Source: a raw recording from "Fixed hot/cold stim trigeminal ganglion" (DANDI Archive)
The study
The authors image larval zebrafish by two-photon microscopy while flowing water is warmed and cooled in a fixed sequence. They target the trigeminal ganglion, which holds the somatosensory neurons of the head; the description also names the lateral hypothalamus.

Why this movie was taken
It is one of many runs, collected plane by plane in several fish. This is fish 81 (6 days old, nac -/-; Elavl3-H2B:GCaMP6s), plane index 0, aimed at the trigeminal ganglion; neighbouring brain and ganglia may be in view. The nuclear calcium sensor brightens as calcium rises with activity. 'vglut' in the file name may mean a second label. Single panel, 0-1073 s, 198 frames, each averaging 5.4 s, so brief events blur; 0.434 µm per pixel, no scale bar. Fixed contrast; no motion or bleaching correction, so tissue shifts can mimic activity. Water: about 24 °C at start, 18.7 at 78 s, 24.5 at 115 s, 29.3 at 167 s, 27.7 at 195 s, 32.5 at 225 s, about 31.5 until 311 s, 18 from 428 to 499 s, 24-25 from 542 to 629 s, 31 from 663 to 735 s, 24.1 at 869 s, 18 from 924 to 978 s, 27.9 at 1023 s, 24.7 at 1052 s, 30.4 at the end.

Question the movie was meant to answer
Does fluorescence of neurons in this plane change with water temperature, and if so, where and when?

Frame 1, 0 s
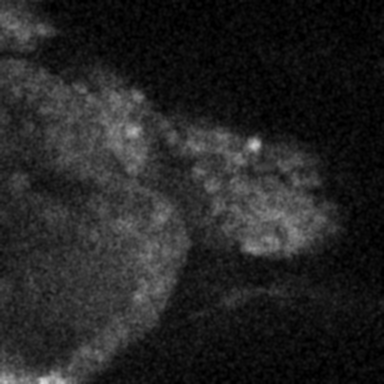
The trigeminal ganglion gathers the sensory neurons of the head. Here it is probably the lobed cluster of nuclei just outside the brain, across a dark gap from the brain's rim of cell bodies, although the anterior lateral line ganglion lies close by in larvae (PMC10423815) and could contribute to the mass. Each neuron sends one branch to the skin and another into the hindbrain. In other work, larval trigeminal nociceptors co-express Trpa1b and the heat receptor Trpv1, and losing Trpa1b spares their response to noxious heat above 37 °C (PMC12633415). A gated channel at the skin would depolarise the endings, spikes reach the soma, and calcium enters through voltage-gated channels and spreads into the nucleus. H2B:GCaMP6s reports that nuclear calcium, with a lag and decay that smooth out individual spikes. The coming warming and cooling steps will test whether separate neurons follow heat, cold, or the change itself, and whether the adjacent brain follows too.

At about 24 °C, most ganglion neurons are dim and similar, consistent with low resting calcium. One nucleus midway along the ganglion's edge stands out, as does a weaker spot near the brain margin. These cells may be spontaneously active or simply express more sensor; a single frame cannot separate the two, so this is only the baseline.

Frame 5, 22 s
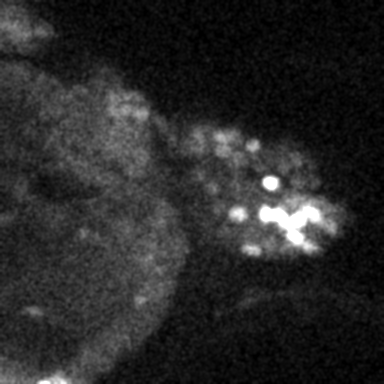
A subset of ganglion neurons fires strongly and almost together while the water is nearly steady. The ganglion is still quiet at 11 s. By 16 s a cluster of nuclei in its outer lobe, plus a few separate ones, has brightened, and by 22 s the cluster saturates and merges, so its cells cannot be counted. Many neighbours stay dim, which argues for selective drive rather than a general rise. The tissue moves by less than 1 µm, too little to light so many nuclei. The continued climb fits calcium accumulating in the nucleus during repeated spiking.

Temperature is an unlikely cause: the water drifts only from 24.2 to 23.7 °C by 29 s, before the real cooling starts. A touch, a flow transient or a struggle could recruit skin afferents, and larval trigeminal neurons also show strong spontaneous calcium peaks in other work (PMC10423815).

The brain joins in at a few points: a nucleus on the margin facing the ganglion and two small sites deeper in the brain brighten at 16-22 s, so the event has a central counterpart, sensory or motor. The neuron bright on the ganglion's edge at the start dims partly by 16 s and recovers by 22 s, so it runs separately.

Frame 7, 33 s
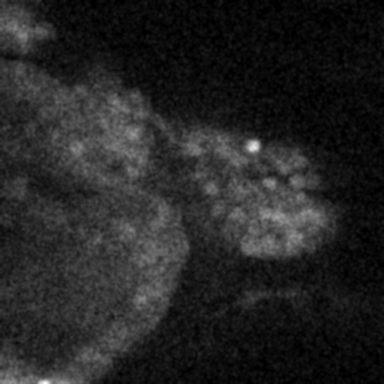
The burst in the outer lobe ends quickly: the merged cluster drops out of saturation by 27 s and is close to its neighbours by 33 s, and the separate bright nuclei fade with it. A fall this fast means these neurons stopped firing, or nearly so, around 22 s, after which calcium was pumped out and the sensor decayed. The surrounding nuclei keep their places and appearance through 33 s, so the loss is real rather than a change of focus.

Both rise and fall happen while the water stays within about half a degree of 24 °C, so the cells were not reporting temperature. A brief touch, flow or movement event, or a spontaneous burst, fits better.

The neuron midway along the ganglion's edge, bright at the start, does the opposite, brightening by 27 s and staying bright. It is therefore driven separately; because its rise precedes the steep cooling, spontaneous activity or great sensitivity to a slight cooling are both possible. The deep brain sites that joined the burst fade with it, consistent with one shared brief event.

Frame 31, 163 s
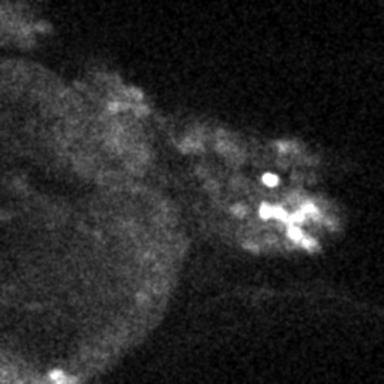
Warming accompanies strong firing of the outer-lobe neurons, but heat did not start it. The cluster stays quiet through the first cooling to 18.7 °C at 78 s and the return to 24.5 °C. It then bursts at 136 s, near 23.5 °C at the bottom of a slight cooling, together with the largest tissue jump so far (over 1 µm), which suggests a movement. It bursts again at 147 s (about 26 °C) and saturates at 163 s (about 29 °C) with the same separate nucleus, while many neighbours stay dim. These are the cells of the first burst. Warmth may raise their excitability while movement or touch triggers them; heat-gated channels are a guess.

The first cooling recruits a different set. The mid-edge neuron stays bright to 87 s, a second neuron in the ganglion's upper outer part climbs from about 40 s to 87 s, and a small nucleus between ganglion and brain peaks at 76-82 s. In the brain, a margin nucleus and a deeper pair peak at 76-82 s. All fade by about 104 s as the water rewarms, a clear cooling response at both levels.

At 163 s another edge neuron, about 13 µm farther out than the mid-edge one, begins to brighten.

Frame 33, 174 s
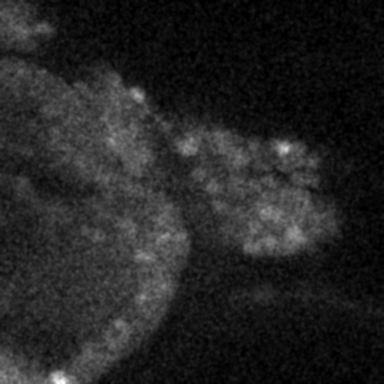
The outer-lobe neurons shut off as the warming ends. The cluster, saturated at 163 s, is only slightly brighter than its neighbours at 169 s, and the separate nucleus is faint by then and lost by 174 s. The nuclei around them keep their positions and appearance, so calcium really fell, much as fast as after the burst at 22 s.

The water peaks near 29.3 °C at 167 s and is still 27.7 °C at 195 s, so these cells go quiet in water warmer than that in which they began bursting. They do not hold their firing in proportion to warmth. Rapid adaptation, silencing by the slight cooling, or a brief non-thermal trigger could each end the burst.

The outer-edge neuron does the opposite, brightening from 163 s and staying bright at 174 s. It is not the cell that was lit during the first cooling: that mid-edge neuron is now dark. The outer one was dim in the cold and switched on as the water reached about 28-29 °C, so it behaves like a sustained warmth neuron, distinct from the bursting cluster. Two patches on the brain margin fade, while one nucleus at its tip keeps brightening, as a central warmth response might.

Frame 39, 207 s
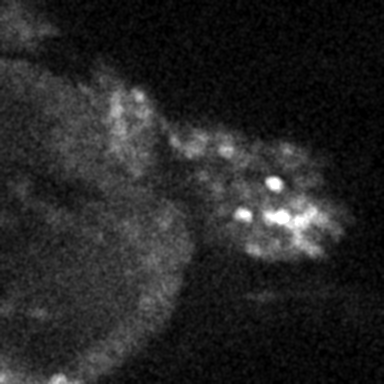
The outer-lobe neurons fire again as the water rewarms. The cluster stays near baseline through 196 s, although the water is still 27.7 °C at 195 s. It lifts slightly at 202 s and partly saturates by 207 s, near 30 °C and on the way to 32.5 °C. Two separate nuclei light up with it, and a few near the brain-facing end brighten modestly. A small tissue shift accompanies the burst but cannot explain so many saturating. Silence in warm water followed by rapid re-recruitment fits sensitivity to rising temperature, though a movement in warm water would look the same. A deep brain site lights with the cluster, as at 22 s.

The outer-edge neuron stays bright through 202 s, dipping only as the tissue shifts at 207 s, consistent with sustained warmth drive.

The brain margin divides. One nucleus at its tip has climbed since about 158 s and keeps rising, following the overall warmth. Two others appear by 185-191 s, peak near 196 s at the end of the mild cooling from 29.3 to 27.7 °C, and fall as warming resumes, which fits a response to even a small drop in temperature. At 207 s margin cells brighten with the cluster.

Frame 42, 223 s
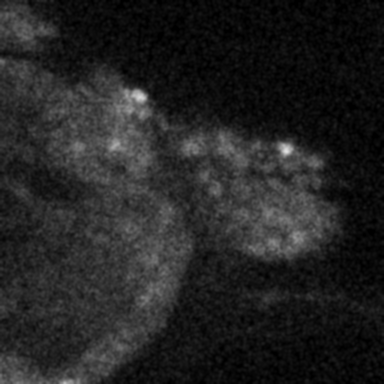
The outer-lobe neurons fall quiet again in the hottest water so far. The cluster leaves saturation by 212 s, stays faintly raised at 218 s and is near its neighbours by 223 s, close to 32.3 °C. Its separate companion brightens a second time at 218 s and is gone at 223 s. Because the cluster fired hard below 29.3 °C, absolute heat alone cannot set its firing. Fast adaptation, sensitivity to how steeply temperature rises, or short movements in warm water all fit. The nuclei hold position at 212 s, so that calcium fall is real; the texture changes a little at 223 s, so a focal shift may sharpen the last step.

The outer-edge neuron is bright at 212 s and stays so through 223 s, having been lit since 163 s whether the water was warming, slightly cooling or near its peak. It therefore tracks warmth itself, which the cluster does not, so the ganglion carries at least two kinds of warm-phase signal.

On the brain margin, the elongated patch fades by 212 s, while the nucleus at the tip is still climbing, a slow build-up that could integrate the heat input.

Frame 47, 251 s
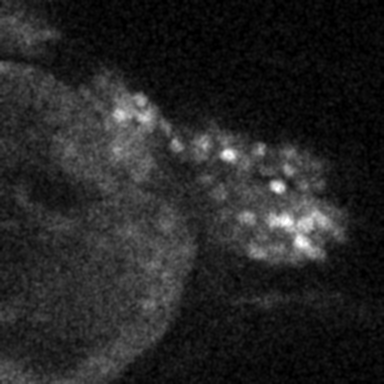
The outer-lobe neurons keep bursting although the water is no longer warming. The cluster and its separate companion brighten strongly at 229 s, are quiet at 234-240 s, return faintly at 245 s and are bright again at 251 s, now with a strong nucleus toward the brain-facing end. The water eases from 32.5 °C to about 31.4 °C meanwhile, so rising temperature cannot be the trigger of each burst. Warmth may put these cells in an excitable state in which small movements, touch or intrinsic activity fire them.

The bursts look real rather than cells moving through focus: surrounding nuclei and the brain's rim keep their texture between bright and dim frames, and signal falls just as fast after every burst. The tissue does jump sideways by about 0.7 µm at 229 s, which fits a small movement. A small nucleus between ganglion and brain rises at 229 and 251 s, and margin nuclei brighten with the cluster, so the events reach the brain.

The outer-edge neuron stays bright with a slow decline, as a sustained warmth response would if it slowly adapted. The margin-tip nucleus peaks at about 229-240 s and then falls, lagging the hottest water.

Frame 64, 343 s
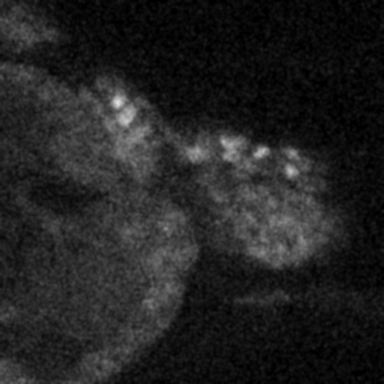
The outer-lobe neurons fire once more in steady warmth and then wind down. The cluster is dim at 256-267 s, bursts strongly at 272 s with its separate companion and the brain-facing neuron, at a constant 31.5 °C, and is quiet again by 278 s. Only weaker activity follows, at 316-321 s, just as the water starts to cool from 31.6 °C. Neither warming nor cooling was under way at 272 s, so the trigger was not a recorded temperature change.

Edge neurons follow slower courses, each its own. A neuron near the brain-facing end peaks around 278 s in steady warmth and then declines. The outer-edge neuron, lit since 163 s, persists to about 340 s and is fading as the water falls below about 29 °C, as a warmth neuron should. The mid-edge neuron, last strong in the first cooling, builds through the warm hold and peaks near 327 s; a deeper one beneath the outer-edge cell and another near the brain-facing end strengthen from 327 s, when cooling has begun. The ganglion is therefore handing over from warmth-related to cooling-related cells.

On the brain margin, one or two nuclei become more distinct from 310 s and brighter by 343 s, again as cooling starts.

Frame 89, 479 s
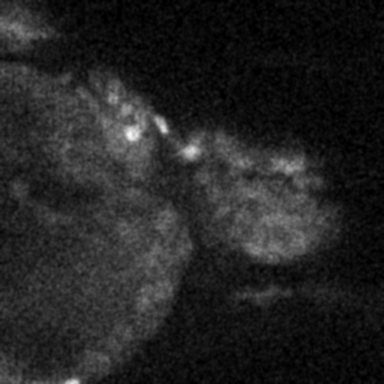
Cooling recruits its own neurons in ganglion and brain, while the outer-lobe cluster shows no common burst down to the 18 °C hold. The ganglion's responses come in sequence. Edge neurons bright at 343-390 s fade by about 440 s, so they signal the fall in temperature more than cold itself. The small nucleus between ganglion and brain is bright from 376 to 409 s and off by 425 s; it was also on at 71-87 s, in the first cooling, which makes it a transient cooling neuron. The neuron at the brain-facing end instead strengthens to about 447 s and stays bright at 479 s, as sustained cold drive predicts. It lies about 15 µm from the neuron that peaked in warmth at 278 s, and was dim then.

The brain margin follows the same pattern: several nuclei peak around 414 s, joined briefly by the deeper pair that also fired in the first cooling. During the hold most weaken, while one stays bright, separating responses to cooling from responses to cold. One of the pair flares again at 463 s. These could be relay neurons, but that is a guess. A slender, unidentified structure brightens beside the ganglion by 458-479 s; slow tissue drift may contribute.

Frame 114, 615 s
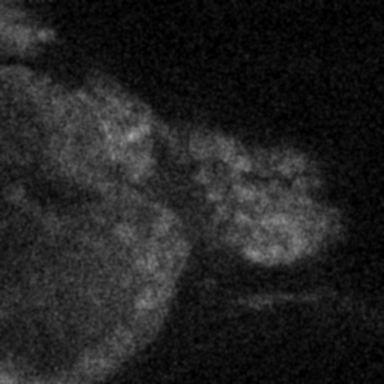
The cold-associated activity winds down as the water rewarms. The brain-facing ganglion neuron, bright through the 18 °C hold, is weaker by 501 s, just after the hold ends, and merges with its neighbours between 523 and 572 s. Since it was dim in steady warmth, this strengthens the case for sustained cold drive. The slender structure beside it fades more slowly, and its thinning suggests that slow tissue drift contributes.

The deeper brain pair fires again around 490 s, still in the 18 °C hold and without a new cooling step; one of the two stays raised until about 512 s. Constant cold can therefore re-excite these cells, so they are not purely detectors of falling temperature.

The brain margin outlasts the ganglion. One nucleus is brightest near 512 s, stays bright until about 572 s, well into the 24-25 °C period, and has largely faded by 615 s; a neighbour peaks at 556-572 s and also fades. They may carry a prolonged after-response or be recruited by rewarming, but spontaneous firing is possible.

The outer-lobe cluster shows no burst during this 6-7 °C rise, as in the first rewarming from cold. Rising temperature alone therefore seems insufficient; these neurons probably also need warmer water or another trigger, though a very brief event could be blurred.

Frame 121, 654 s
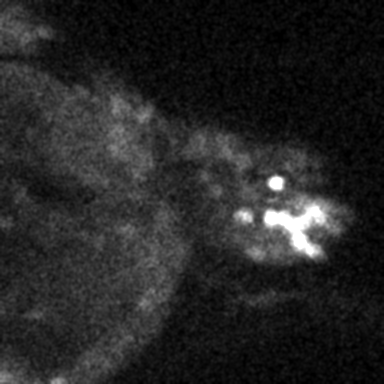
The outer-lobe neurons are recruited again as the water warms past 25 °C. They are quiet through the 24-25 °C period apart from one nucleus in the outer lobe that flares alone near 637 s. The cluster then saturates at 654 s, near 29.5 °C and on the way to 31 °C, with one separate nucleus and a weaker companion. Many neighbours stay dim, so the drive is selective. Silence in the slow rewarming to 24-25 °C, followed by this burst, fits a need for warmer water or a steeper rise, but the bursts near 24 °C at 22 and 136 s mean heat cannot be the only trigger.

The jump within one frame suggests near-synchronous, strong spiking with large nuclear calcium entry. The texture of ganglion and brain also changes somewhat at 654 s, so a small shift, perhaps from a movement, may sharpen the onset.

The two deep brain sites that fired with the cluster at 22 s light again at 654 s, so these bursts have a repeatable central partner. Whether it receives the ganglion's input or reports a motor act is not shown. On the brain margin, a bright patch persists to 632 s and fades by 643 s.

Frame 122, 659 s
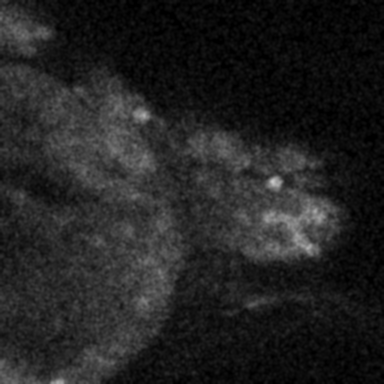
The outer-lobe neurons lose most of their signal within one frame, although the water is still warming, from about 29.5 to 30.5 °C. The saturated cluster falls to a faint branched trace of the same shape, its brain-side companion nearly vanishes, and the separate nucleus dims but stays clearly above its neighbours. The leftover signal in the same nuclei means that real calcium entry is now decaying, so this was a brief burst and not sustained coding of warmth.

The drop is similar to those after earlier bursts, when the tissue kept its appearance, so it mostly reflects how briefly these neurons fire. Here, however, the texture of brain and ganglion does change, and one brain-margin nucleus sharpens at the same moment, so a focal shift probably exaggerates the step. A heat-evoked body movement could produce both burst and shift, as suspected at 136 s, but that is a guess. The deep brain sites go dark together with the cluster. The brain-margin nucleus cannot be called heat-driven.

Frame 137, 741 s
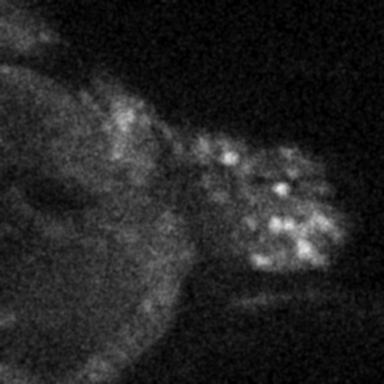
The outer-lobe neurons fire in a train of separate bursts while the water is held near 31 °C, rather than staying on. After the cluster fades, one of its nuclei flares alone at 676 s. The whole cluster and its separate companion then burst at 681, 692, 708 and 741 s, the middle two strongly, and drop to near baseline between them. The water stays within 31.1-31.4 °C, so each burst lacks a recorded temperature change. Warmth seems to set an excitable state, while an unrecorded trigger such as movement or touch, or an intrinsic rhythm, sets the times. The nuclei stay in place and many neighbours stay dim, so these calcium rises are real.

Edge neurons follow a slower course. The outer-edge one, dark since cooling below 29 °C around 350 s, builds from 676 s, stays bright to 735 s and dims at 741 s, repeating its sustained warmth response with a lag of about 15 s. A neuron near the brain-facing end strengthens from 697 s and persists, as it did in the earlier warm hold, so a delayed warmth response fits both.

An elongated brain-margin patch brightens alongside the cluster at 741 s, as at 207 s, hinting at a linked central response.

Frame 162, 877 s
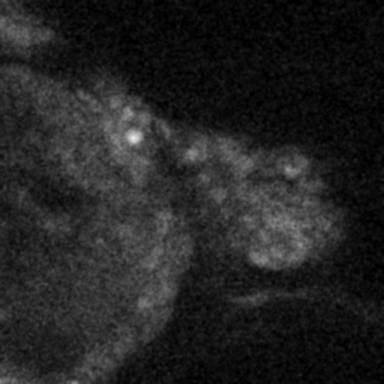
Cooling from about 31 °C ends the outer-lobe bursting, but not at once. The cluster is quiet by 746-763 s, bursts once more at 768 s with its separate companion, when the water has already cooled to about 29.6 °C, and then stays silent through 877 s, near 24 °C. A burst during cooling again shows that rising temperature is not required, while the silence afterwards fits a need for warm water.

The edge neurons repeat their earlier hand-over. The outer-edge warmth neuron is dark by about 784 s, below 28 °C. Two neurons near the brain-facing end, the mid-edge neuron and the deeper one beneath the outer edge are bright at 768-806 s and fade by about 855 s, although the water is still falling slowly. The same cells, except the one that led in warmth, also brightened in the earlier cooling from warmth, so they most likely signal fast cooling from warm water, whatever the final temperature.

On the brain margin, one site stays bright through 806 s, long after the main bursts ended. By 833 s an adjacent nucleus brightens and largely replaces it; this is the nucleus that stayed bright through the earlier 18 °C hold, now recruited as the water drops below about 25 °C.

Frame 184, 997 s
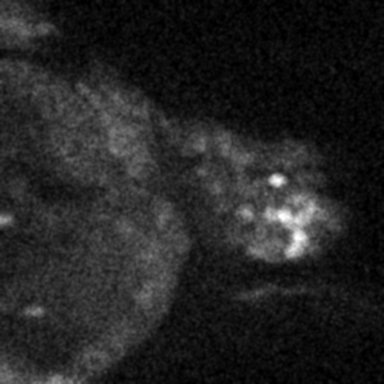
The brain margin repeats its cooling pattern for the third time, the best evidence here for a central cold response. As water falls from about 24 to 18 °C, the nucleus already bright at 877 s intensifies, a neighbour joins it from 899 s, and the deeper pair rises by 915-937 s. By 959 s the pair and neighbour have faded while the first nucleus persists through the hold. It then fades step by step from 981 to 997 s as the water rewarms, as sustained cold drive predicts. The brain-facing ganglion neuron is raised over the same period, more weakly than in the longer hold, and also goes dark by 997 s.

The outer-lobe cluster stays quiet through the cold, apart from one lower nucleus that lights from about 981 s. It then bursts strongly at 997 s with its separate companion, near 25 °C and at the steepest warming of the recording, about 0.3 °C per second. A response to steep warming fits, as does a movement. Two deep brain sites brighten at 991 s and peak with the cluster; they are the sites that joined the bursts at 22 and 654 s, so they are co-active neurons rather than cells brought into focus.

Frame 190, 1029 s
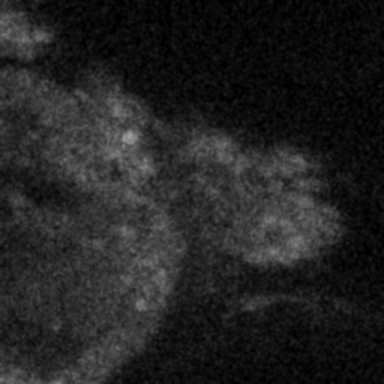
The outer-lobe neurons fall silent while the water is still warming. The cluster drops from its strong burst to a faint glow by 1002 s, its separate companion is barely visible then and lost by 1008 s, and neither fires again through 1029 s, although the water reaches 27.9 °C at 1023 s. Firing near 25 °C during steep warming but not at this higher temperature argues against coding of temperature level. A response to steep warming followed by adaptation, or to a movement, fits better. The fall is as fast as after most earlier bursts and the tissue keeps its texture at 1002 s, so the neurons probably just stopped firing. The deep brain sites dim together with the cluster, as after the earlier joint bursts.

On the brain margin facing the ganglion, one nucleus brightens from about 1013 s to 1024 s and remains raised at 1029 s. It is probably the cold-hold nucleus that faded with rewarming. From about 1010 s, however, the brain slides by several micrometres and its texture changes, so the plane is drifting. This rise may be the cell coming back into focus, and cannot be read as a warming response.

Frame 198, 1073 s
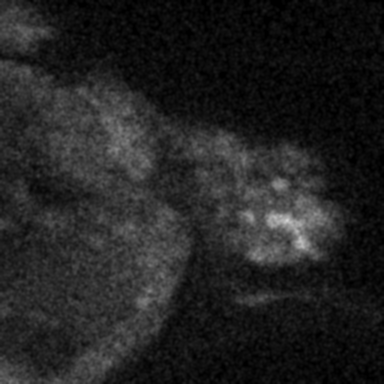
The outer-lobe neurons fire again at the end of the final warming. The cluster stays near baseline while the water cools from 27.9 to 24.7 °C and is still quiet at 1068 s. It then brightens at 1073 s, near 30.4 °C, with its separate companion and the brain-side one, while many neighbours stay dim. The same set has now been recruited in several warmings, yet also in steady warmth, in early cooling and near a steady 24 °C. Warm water therefore favours these bursts without fixing their times. The tissue also shifts at 1073 s, as in many of the bursts, which keeps a body movement in play as the trigger.

The brain-margin nucleus dips at 1035 s, brightens again at 1046-1051 s and fades by 1068 s as the water rewarms. Its rise falls within the drift of the plane and is uncertain, but by 1051 s the tissue looks as before, so the later fall is better supported and fits a cell favoured by cold and silenced by warming. Ganglion edge neurons brighten only slightly around 1051-1057 s, too weakly to call a cooling response.

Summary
Trigeminal neurons carry head-skin temperature signals to the hindbrain; spikes raise nuclear calcium, which H2B:GCaMP6s reports with a lag. In this plane, probably through the trigeminal ganglion, three behaviours separate. First, outer-lobe neurons with one separate companion fire brief, near-synchronous bursts: at 16-22 s and 136 s near a steady 24 °C, at 147, 163 and 207 s in warming, at 229, 251, 272, 681, 692, 708 and 741 s in nearly steady warmth, weakly at 321 s and again at 768 s in early cooling, and at 654, 997 and 1073 s in later warmings. They are silent in both 18 °C holds. Second, one outer-edge neuron stays bright through each long warm period (about 163-343 and 676-735 s), a sustained warmth response. Third, other edge neurons brighten in cooling, and the brain-facing one in the cold holds. The brain margin and a deeper pair respond in all three coolings, one margin nucleus persisting through both 18 °C holds. A few margin cells and two deep brain sites fire with some outer-lobe bursts.

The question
Yes, in some neurons. The clearest temperature-following cells are the outer-edge ganglion neuron (bright above about 28-29 °C), edge neurons active in cooling (about 330-440 and 750-840 s), the brain-facing neuron (strongest at 414-512 s, weaker at 915-975 s), and brain-margin cells: transient at about 60-95, 400-450 and 900-955 s, sustained at about 400-570 and 830-980 s. The brightest cells, the outer-lobe cluster, are favoured by warm water but not locked to it, since many bursts lack a recorded warming. Tissue displacement was about twice as large on burst frames (0.34 against 0.16 µm), so movement or touch is a candidate trigger; no behaviour was recorded. Focal change limits mainly 659 s and 1010-1045 s. In the adjacent plane of this fish, recorded separately, the cluster again burst in warm water but at different moments, and the same outer-edge position again followed warmth.

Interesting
1. The same outer-lobe neurons burst together, mostly in warm water, with deep brain sites joining at 22, 207, 654 and 997 s. They may be polymodal heat and touch neurons, respond to struggles made in warmth, or fire spontaneously as trigeminal neurons do elsewhere (PMC10423815). Co-activation is nearly certain; its cause is not. Test with tail tracking, then paralysis, with separate touch and heat stimuli and faster volumetric imaging.

2. The brain seems to divide cooling into a transient response (margin neighbour and deeper pair) and a sustained one (one margin nucleus), in the first cooling and at about 400-479 and 899-980 s. They could be relays computing change and level. Confidence is moderate: the timing repeats, but the pair also fires within the long hold. Test with repeated cold steps, registered volumes and ablation of ganglion neurons.

3. Neighbouring edge neurons carry different signals: warmth, cooling and cold, in separate nuclei within tens of micrometres. Confidence is moderate for warmth and cooling, since each repeats and a second plane agrees, and lower for cold, where the second hold was weaker. Test with randomised steps and TRP-channel labelling or mutants.

